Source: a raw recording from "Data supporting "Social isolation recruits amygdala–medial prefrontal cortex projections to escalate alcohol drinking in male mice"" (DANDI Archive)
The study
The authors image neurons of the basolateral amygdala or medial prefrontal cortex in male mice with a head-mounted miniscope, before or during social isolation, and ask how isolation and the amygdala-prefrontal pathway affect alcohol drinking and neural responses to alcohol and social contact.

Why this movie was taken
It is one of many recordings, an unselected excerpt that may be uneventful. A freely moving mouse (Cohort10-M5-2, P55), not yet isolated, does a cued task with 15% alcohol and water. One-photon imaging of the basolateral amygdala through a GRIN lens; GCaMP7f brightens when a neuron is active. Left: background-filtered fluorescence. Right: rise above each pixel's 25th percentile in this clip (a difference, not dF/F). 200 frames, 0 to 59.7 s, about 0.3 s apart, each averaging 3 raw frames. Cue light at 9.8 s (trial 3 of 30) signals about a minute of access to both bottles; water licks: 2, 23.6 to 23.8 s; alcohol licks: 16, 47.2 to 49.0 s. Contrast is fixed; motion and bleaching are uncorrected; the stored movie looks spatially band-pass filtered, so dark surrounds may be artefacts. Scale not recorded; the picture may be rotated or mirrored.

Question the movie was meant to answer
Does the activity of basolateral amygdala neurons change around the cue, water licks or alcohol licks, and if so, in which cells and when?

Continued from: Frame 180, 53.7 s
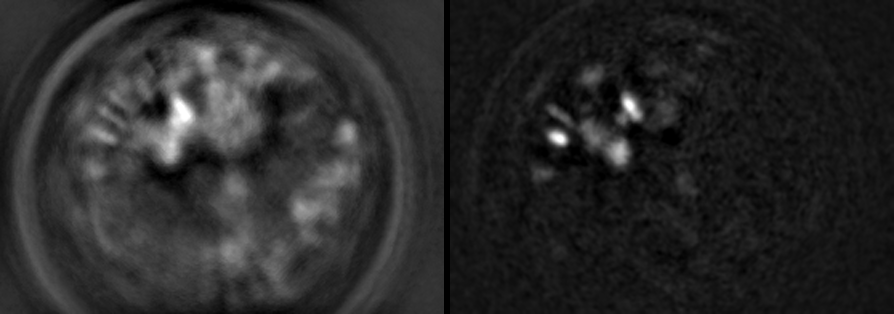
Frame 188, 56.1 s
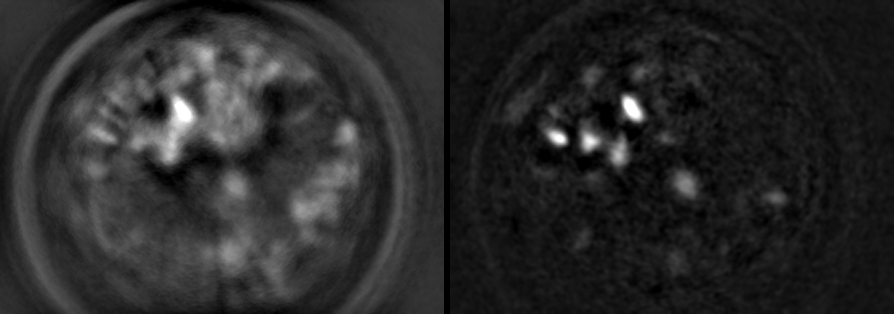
Five to seven seconds after the last alcohol lick, basolateral amygdala activity spreads beyond the central cluster again, cell by cell and with no known event to trigger it. In the lower half, a soft patch below the cluster climbs steadily from about 54.6 s and also stands out in the filtered view, probably a slightly out-of-focus cell firing repeatedly. A flank cell joins only at 55.8 s. The inner far-side cell condenses out of a diffuse glow after 55.2 s and is bright by 56.1 s, while the elongated central cell stays strongest, which suggests continued spiking. The alcohol-linked far-side rim cell is nearly at baseline by 55.8 s, so its calcium rise does not persist long after drinking.

Rim arcs strengthen and dark gaps open around the inner far-side cell, so movement may sharpen its outline. The lower-half patch holds one position as it builds, favouring calcium entry. The outer far-side cell peaks near 54.9 s and then eases while the oblique streak stays low, so the two do not simply exchange signal.

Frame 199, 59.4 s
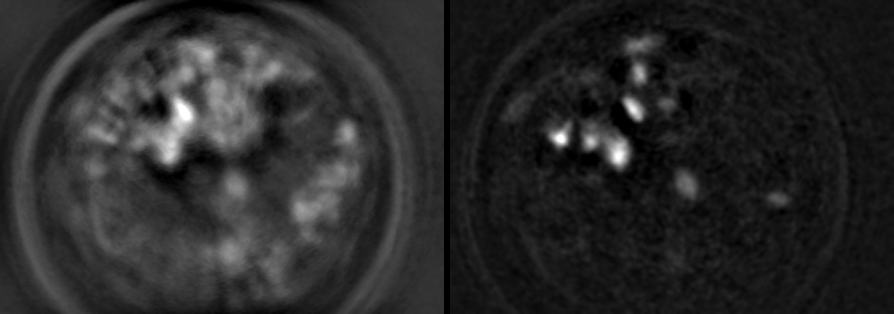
Seven to ten seconds after the last alcohol lick, basolateral amygdala activity passes between neighbouring neurons of the central cluster, with no recorded event to trigger it. The inner far-side cell peaks near 56.7 to 57.3 s and fades, and the elongated central cell dims from about 57.3 s, consistent with slowing spikes and calcium clearance. Meanwhile the lower-tip cell climbs steadily from 57.3 s to become one of the strongest signals, probably through repeated firing. A cell above the central one is distinct by 56.7 s and persists, and a diffuse patch nearer the upper rim follows from 58.8 s. The lower-half and flank cells ease slowly.

The outer far-side cell brightens again after about 57.3 s and by 59.4 s gains a short tail that runs across, not along, the nearby stripes. The tail could be its own process or a neighbour, and a focus change is not excluded. No cell near the far-side rim regains the brightness seen during drinking. That keeps the second rim cell the best alcohol-linked candidate, but against this continual turnover one bout cannot establish the link.

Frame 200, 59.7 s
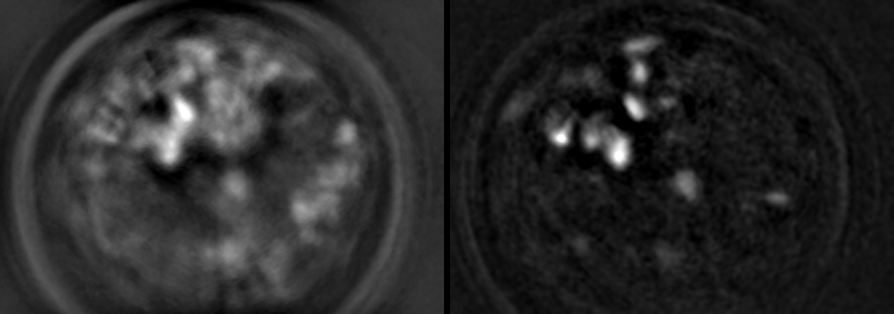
In this last 0.3 s, about 10.7 s after the final alcohol lick, the basolateral amygdala keeps nearly the same active set. The lower-tip cell strengthens slightly, which fits continued spiking, while the elongated central and inner far-side cells ease, as expected during calcium clearance. The outer far-side cell keeps its short tail, whose origin remains unclear. Two faint patches in the lower half are too weak and brief to call firing.

Over the whole minute, small groups of neurons turn over continually, many of them the same cells firing again, and neither the cue nor either drink recruits the field as a whole. The candidates are a lower-field cell about a second after the cue, a narrow cell after the water licks, and three cells during alcohol drinking, led by the second far-side rim cell. The lower-field cell rose again near 19 s without a cue, which weakens it; the rim cell's timing fits best, since it rose strongly only then. Rises just as numerous occur without a recorded event. Testing whether any of these cells is tuned would require repeated trials, motion correction and the animal's position.

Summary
Basolateral amygdala principal cells, restrained by local interneurons, link sensory cues to reward or threat. When one fires, calcium enters and GCaMP7f brightens. Throughout this minute small groups of neurons took turns being active, mostly in and beside the central cluster, while the lower half joined intermittently; many were the same cells firing again. This turnover was under way before the cue. After the light at 9.8 s, one lower-field cell peaked at 11.1 to 11.7 s and had lost about two thirds of its rise by 14.4 s; it rose again, more weakly, near 19 s without a cue. Activity increased at 17 to 20 s and mostly subsided before the water licks. A narrow cell rose from about 24.3 s, after those licks, and was still visible at 30.6 s. New sets followed at 31 to 36 s without a recorded event. One central cell dominated from 42.3 s, was already declining when alcohol licking began, and kept falling as a far-side rim cell brightened (47.7 to 49.2 s) and then faded by about 56 s. Cluster neighbours kept exchanging activity to the end. Brief tissue shifts, notably at 14.7 to 16.2 s, disturbed outlines but were under a tenth of a cell's width, too small to explain the sustained rises.

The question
The movie answers this only partly. Activity changes around all three events, but neither the cue nor either drink recruits the field as a whole. The candidates are a lower-field cell 1 to 2 s after the cue (weakened by its uncued rise at 19 s), a narrow cell that starts 0.5 to 1 s after the water licks and peaks at 26.7 to 27.3 s, and three cells whose largest rise in the minute falls at the alcohol bout: a far-side rim cell (from 47.7 s, bright by 48.9 s), a cell just above the inner far-side cell and a small cell on the cluster's flank side (both from about 48.3 s). The rim cell's timing fits best. A neighbouring rim cell rose after both drinks, peaking at 27.0 and 47.7 s. Comparable rises occur before the cue and at 31 to 36 s and 52 to 60 s without a recorded event, so one trial with uncorrected motion cannot show that any cell is tuned.

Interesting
1. The dominant central cell rises about 6 s before alcohol contact, is strongest near 44 s and again at 46.5 s, and is falling before the first lick. It may signal approach, but drinking did not start its decline, and overlapping sites were bright near 32 s and from 53 s without any recorded event. Display clipping hides its true peak. Confidence in an anticipatory role is low. Aligning its activity to tracked position, bottle entry and first lick over all 30 trials would test this.

2. Some signals last many seconds: the elongated upper-rim cell rises from about 17 s, peaks near 21 s, halves by 28 s, partly recovers, and drops below half again only after about 32 s. Single bursts rarely last so long with GCaMP7f, so sustained or repeated firing is likely (moderate confidence), though neuropil or slow focus drift could contribute. Motion-corrected source extraction and spike inference, or electrophysiology, could check.

3. The flank group stays bright in the filtered view yet seldom rises much, apart from one lower cell near 37 s. These cells could express more indicator, lie closer to focus, or fire steadily enough to raise their own baseline. I am confident of the pattern, not its cause. Longer recordings, an activity-independent fluorophore and post-hoc interneuron staining could separate these.

